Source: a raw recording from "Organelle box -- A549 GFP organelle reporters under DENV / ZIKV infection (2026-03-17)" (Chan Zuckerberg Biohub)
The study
Live human A549 lung adenocarcinoma cells, each well carrying one GFP-tagged organelle marker, were imaged in 3D every 6 hours on a spinning-disk confocal, uninfected or infected with dengue or Zika virus.

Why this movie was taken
It is one field of an uninfected control well (A4), for comparison with dengue-infected fields (well C4) filmed with the same marker, layout and fixed contrast. Nobody chose it for what it shows, and it may be uneventful. Left panel: GFP-tagged SLC3A2, a plasma membrane marker, as a maximum projection that may not span the cells' whole depth; gamma 0.7, and the brightest parts can saturate. Right panel: the same field in label-free phase, one plane, reconstructed from brightfield. 0.353 µm per pixel. Five frames, at 0, 6, 12, 18 and 24 h after the first frame; filming began a few hours after virus was added to the infected wells. Cells can move, divide or detach unseen between frames. No correction for bleaching, drift or focus was added. Fields of one well may overlap and are not independent replicates.

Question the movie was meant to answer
Without virus, do the number, shape and arrangement of the cells and the distribution and brightness of SLC3A2-GFP change over 24 h, and if so how?

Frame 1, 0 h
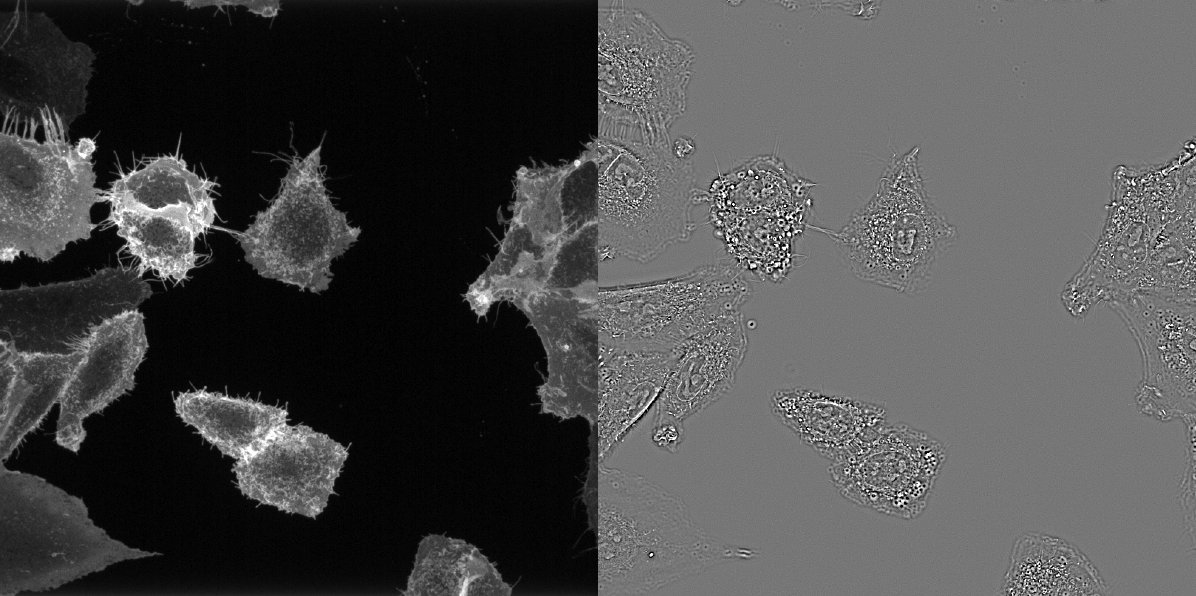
SLC3A2 (CD98hc) is a single-pass glycoprotein that pairs with light chains such as LAT1 and xCT, brings them to the plasma membrane for amino acid exchange, and also binds β-integrin tails, linking nutrient uptake to adhesion. The GFP tag therefore outlines the surface of these A549 cells. Without virus, the film tests how far ordinary growth, crawling and division alone change that surface over 24 h, the baseline for judging dengue.

At the start the culture is sparse and attached, with small islands and near-solitary cells around open substrate that they could spread or divide into. SLC3A2 is mainly at the surface: it marks cell edges, fine filopodia or retraction fibres, and short flecks over the cell bodies that are probably microvilli. The darker centres probably mark nuclei. Signal is strongest where paired cells touch, as expected where two membranes overlap or stand upright, so this need not mean recruitment. The two pairs could be recent sisters, but no division is visible. A thin membrane strand joins the brightest pair to the triangular cell beside it, perhaps left as they moved apart. Neighbouring cells differ widely in brightness, probably in tagged-protein level. The brightest pair is also compact and full of refractile granules, possibly vacuoles or lipid droplets, so uninfected cells already vary.

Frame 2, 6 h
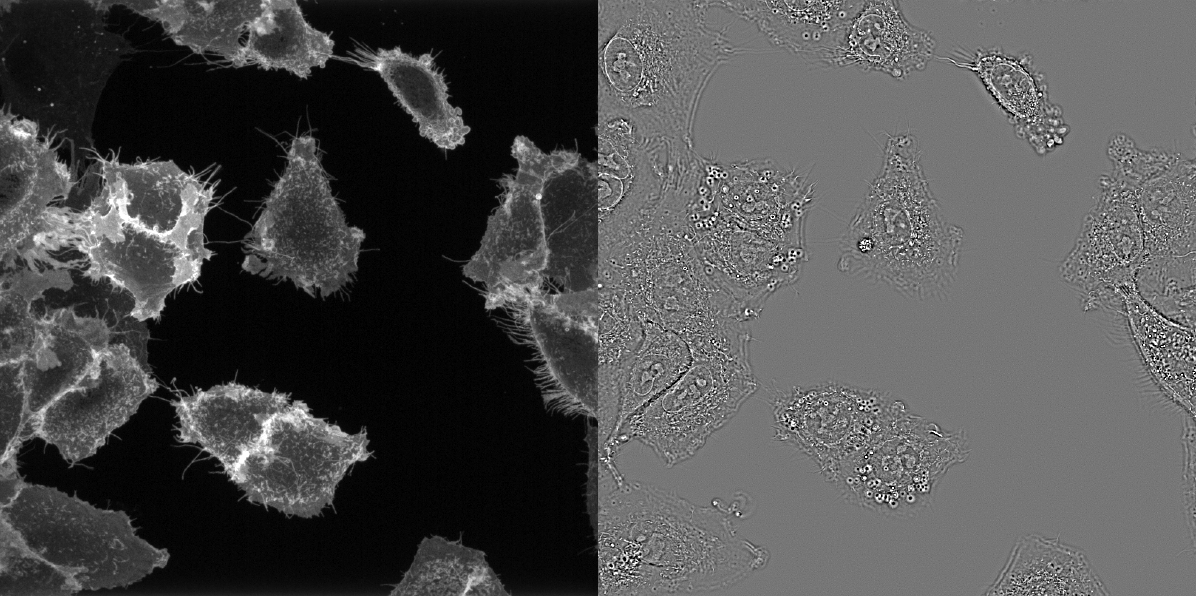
Over these 6 h the uninfected cells spread, moved and made new contacts, with no field-wide change in SLC3A2 brightness. The brightest pair flattened: its dense surface folds gave way to smoother membrane, probably because spreading draws on folded reserves, and its granules now sit mainly toward the edges. Sharp-edged, even SLC3A2 patches along the pair's junction look like thin lamellae overlapping, which supports doubled membrane over selective recruitment. The pair also met the cell on its island side through a fringe of interlocking protrusions, and the lower pair now touches that island through fine filaments.

The thick strand to the triangular cell is gone, replaced by thinner filaments, so these links turn over while that cell barely moves. At the top, cells extend further into the field, and an elongated newcomer, blebbed at its far end, remains tethered to a neighbour. It could be migrating, with the tether a retraction fibre, or be a recent daughter; no mitosis was caught.

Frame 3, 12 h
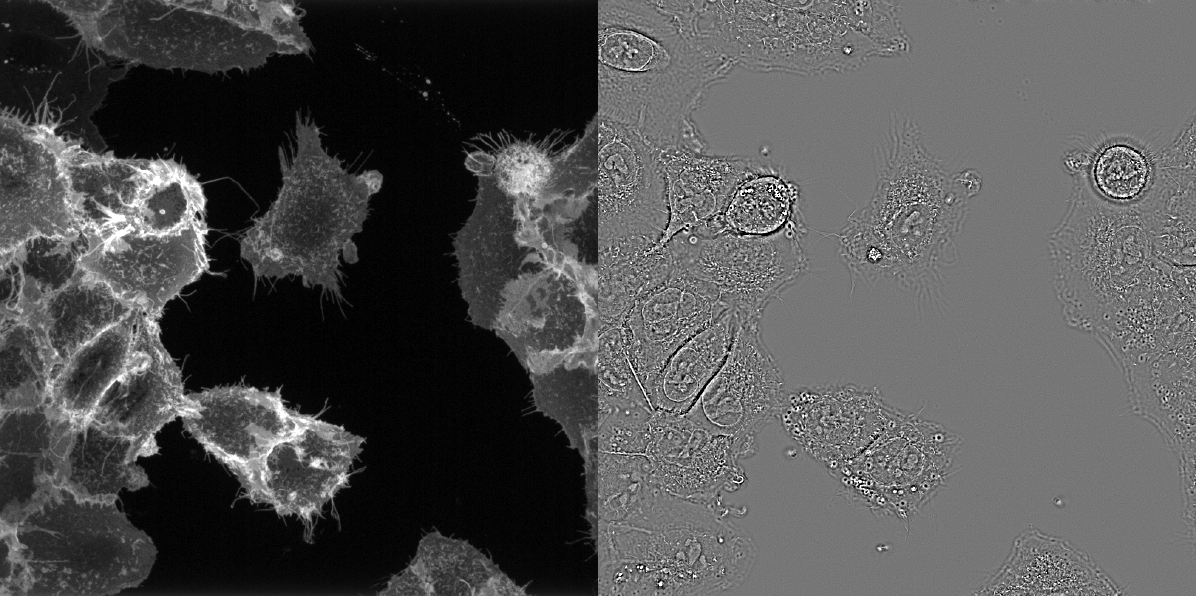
The uninfected island grows more crowded while other cells move through the gap. The blebbed newcomer has gone, leaving a line of SLC3A2-positive specks, about 43 µm long, along its old tether and footprint. These are probably remnants of broken retraction fibres, which favours migration over a daughter staying put. A few fainter specks already crossed this ground at 0 h, so other cells had probably crawled here before. The trail stops where the newcomer's front had been, so it does not show where the cell went. About 10 µm beyond, on the opposite island, sits a rounded cell with a bleb, densely folded SLC3A2-rich surface and a fringe of fibres up to about 8 µm long. It may be the migrant or an island cell. The fringe suggests it was spread here before rounding, perhaps for mitosis, though phase shows no clear metaphase plate and interphase cells rounding after losing adhesion also leave such fibres [PMC10165398].

In the brightest pair's place, a compact, partly rounded cell carrying granules has replaced the upper partner, between two flatter cells. It has probably rounded up where it was. Its dark centre inside a bright SLC3A2 rim may mean its dome rises beyond the projection, so this need not be marker loss.

The lower pair's filaments have become a firm contact with the island, whose cells are narrower and fill former gaps. The triangular cell stays put, still linked by thin filaments. SLC3A2 remains at the surface.

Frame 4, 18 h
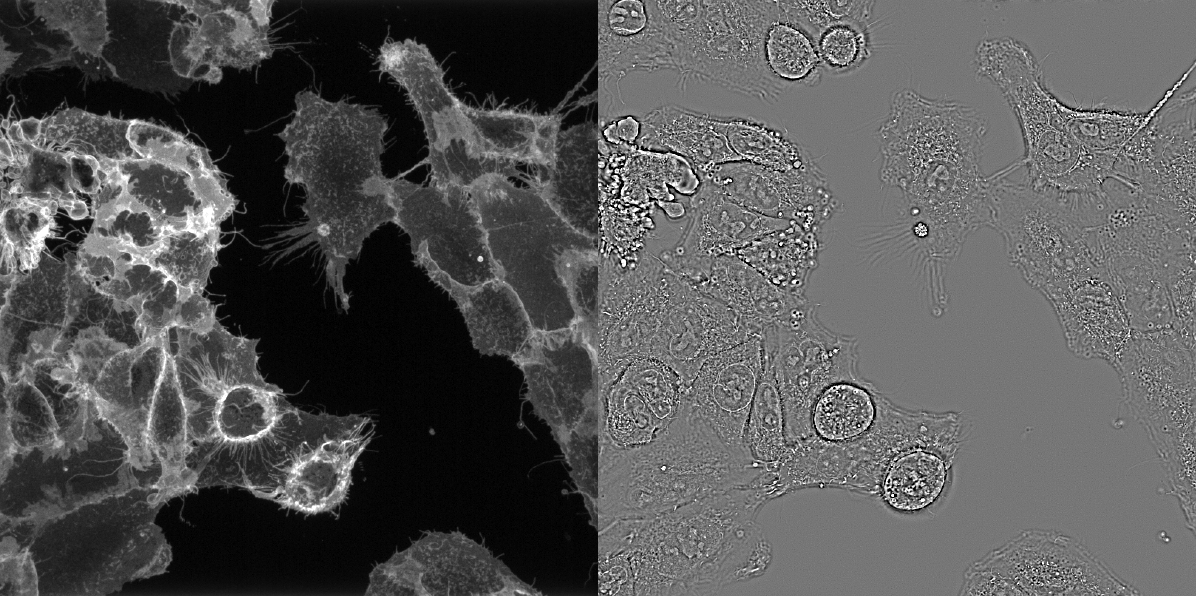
Without virus, this culture now shows rounding, respreading and probable cell death. In the upper island, a flat cell has given way to a refractile mass of large SLC3A2-rimmed blebs that has pulled back from its neighbours, opening a gap. It is probably dying, though live blebbing is possible, so the dengue comparison needs to allow for some background death.

Two smooth, round cells sit where the lower pair lay, both still tied down by SLC3A2-positive retraction fibres. They may be the pair rounding for mitosis, but no metaphase plate is visible. Between them a thin, dim cell with its own nucleus has spread out from the island. Two more rounded cells abut at the top and could be new sisters, and a domed island cell holds two nuclei side by side, either just divided or binucleate.

The compact cell in the bright area has gone. At least five flatter cells lie where three had been, by division or entry, sharing scalloped, smooth SLC3A2 patches, as expected of overlapping lamellae. The rounded cell opposite has also gone. Two adjoining cells with neighbouring nuclei now lie there, consistent with division, and one reaches back over much of the speck trail.

The triangular cell no longer stays put: its nucleus has shifted about 18 µm, leaving a fan of retraction fibres over its old footprint. It now touches the opposite island mainly because that island's front advanced roughly 16 to 21 µm, while the cell's own facing edge moved only about 5 µm. SLC3A2 remains at the surface.

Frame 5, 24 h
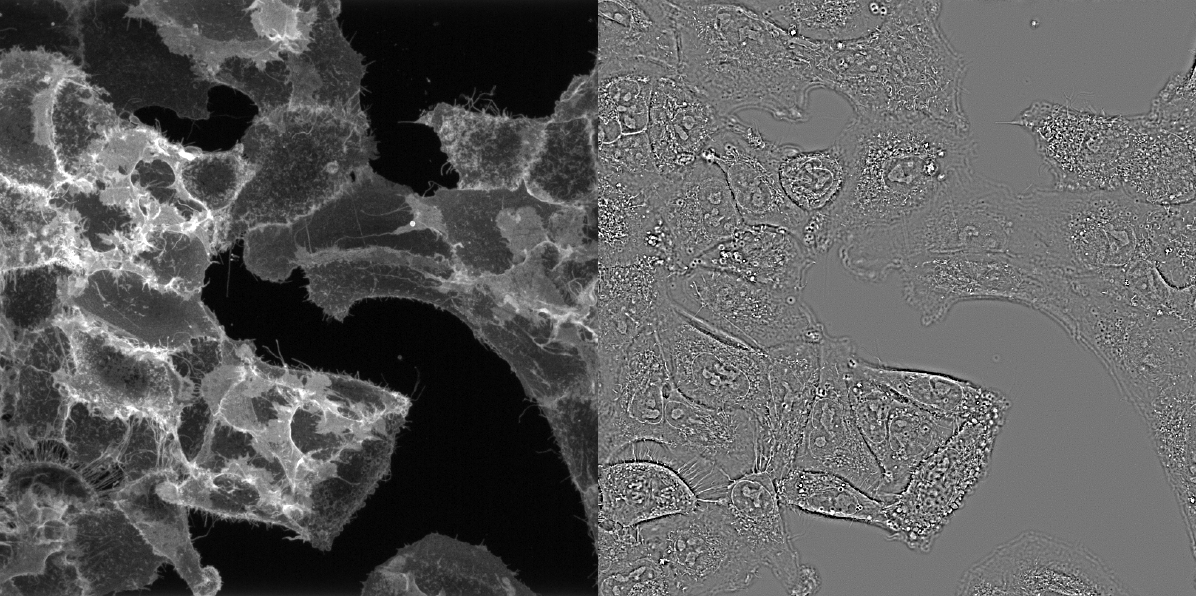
The uninfected cells have closed much of the gap, covering about 74% of the field against 64% at 18 h, and the two islands now meet. Cells from the top spread down, while flat cells of the island beyond the triangular cell push broad lamellae across the ground its fan of fibres had occupied. The triangular cell, its nucleus about 14 µm back from the island it had touched, now joins both sides.

The two round cells have been replaced by a cluster of closely packed, mostly flat cells with at least five nuclei, two of them pressed together. This favours mitotic rounding, division and respreading, although the thin cell that had spread between them and other incoming neighbours must account for some. The cluster's outer member is dim and foamy, probably vacuolated. The abutting round cells at the top have also flattened. In the new cluster, scalloped, smooth SLC3A2 patches probably mark lamellae sliding over neighbours. At the lower left, a domed cell holds taut SLC3A2-positive strands, so rounding continues.

The blebbed mass has gone and its gap has closed. A spread, granular cell with dense SLC3A2-positive surface folds lies there; it could be the same cell recovered or a neighbour that covered the site, so my earlier reading of probable death is now unresolved.

Over 24 h the bright SLC3A2 area nearly tripled, but cell cover doubled, so most of the gain is more cells. Strongly bright membrane rose only from about 15 to 20% of the covered area, as expected of crowding and overlap. The marker stayed mainly at the surface, without a clear field-wide shift in brightness in non-overlapping membrane.

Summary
SLC3A2 (CD98hc) is known to carry amino acid transporters to the plasma membrane and to bind β-integrin tails. Here its GFP tag shows how uninfected A549 cells remodel their surface as they spread, move and crowd. At 0 h, small islands, pairs and a triangular cell bordered open substrate. By 6 h the brightest pair had flattened and joined its neighbours, probably drawing on folded membrane. At 12 h one island was denser, a departed cell had left membrane specks along its footprint, and individual cells had rounded. At 18 h two smooth round cells, tied down by retraction fibres, stood where the lower pair had been, and an upper-island cell blebbed heavily. By 24 h mostly flat cells clustered at the round cells' site, consistent with mitosis and respreading, though no metaphase plate or clear cleavage was captured. The blebbed mass had gone, by death or recovery. The triangular cell moved little until 12 h, was met by 18 h mainly by the opposite island's advance, and helped bridge the islands by 24 h.

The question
The movie answers partly. Cell cover clearly increased, from about 36% of the field at 0 h to 74% at 24 h, and crowding with it. Cells changed from isolated, compact or triangular shapes to packed, overlapping sheets, with transient rounding at 12 and 18 h. Visible nuclei at least roughly doubled, by a rough count in one phase plane, but division and entry from outside the field cannot be separated. SLC3A2 stayed mainly at the surface throughout. Its bright area nearly tripled, mostly because more of the field held cells: strongly bright membrane was 14 to 17% of the covered area until 18 h and about 20% at 24 h, and median signal over cells was flat until 18 h, then about 15% higher. Other uninfected fields also brightened as they filled, so crowding must be matched before blaming or clearing dengue. Saturation, gamma, partial depth, uncorrected focus and bleaching prevent a firm brightness measurement. One field cannot establish the baseline for dengue.

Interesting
Neighbouring cells share smooth, scalloped SLC3A2 patches at 6, 18 and 24 h. These probably mark lamellae sliding over one another, suggesting weak contact inhibition. I am fairly confident of overlap, but less so that it excludes SLC3A2 recruitment. Mixing cells with differently coloured membrane markers, with fast z-stacks, would separate the two.

At 12 h, SLC3A2-positive specks lie along the departed cell's tether and footprint, where fainter specks already lay at 0 h. They could be broken retraction fibres or migrasomes, which form as swellings on such fibres [PMC9950420]. I am fairly confident they are left-behind membrane, but unsure which type, and they do not show where the cell went. Frequent imaging with tetraspanin-4 labelling would test this.

The brightest pair and the lower pair carried conspicuous refractile granules from 0 h, and cells at both sites still held them at 12 and 18 h, while many neighbours had few. They could be lipid droplets or vacuoles, and a link to SLC3A2 level is only a guess. Lipid and lysosome dyes, scored against GFP across many cells and in untagged controls, would test it.

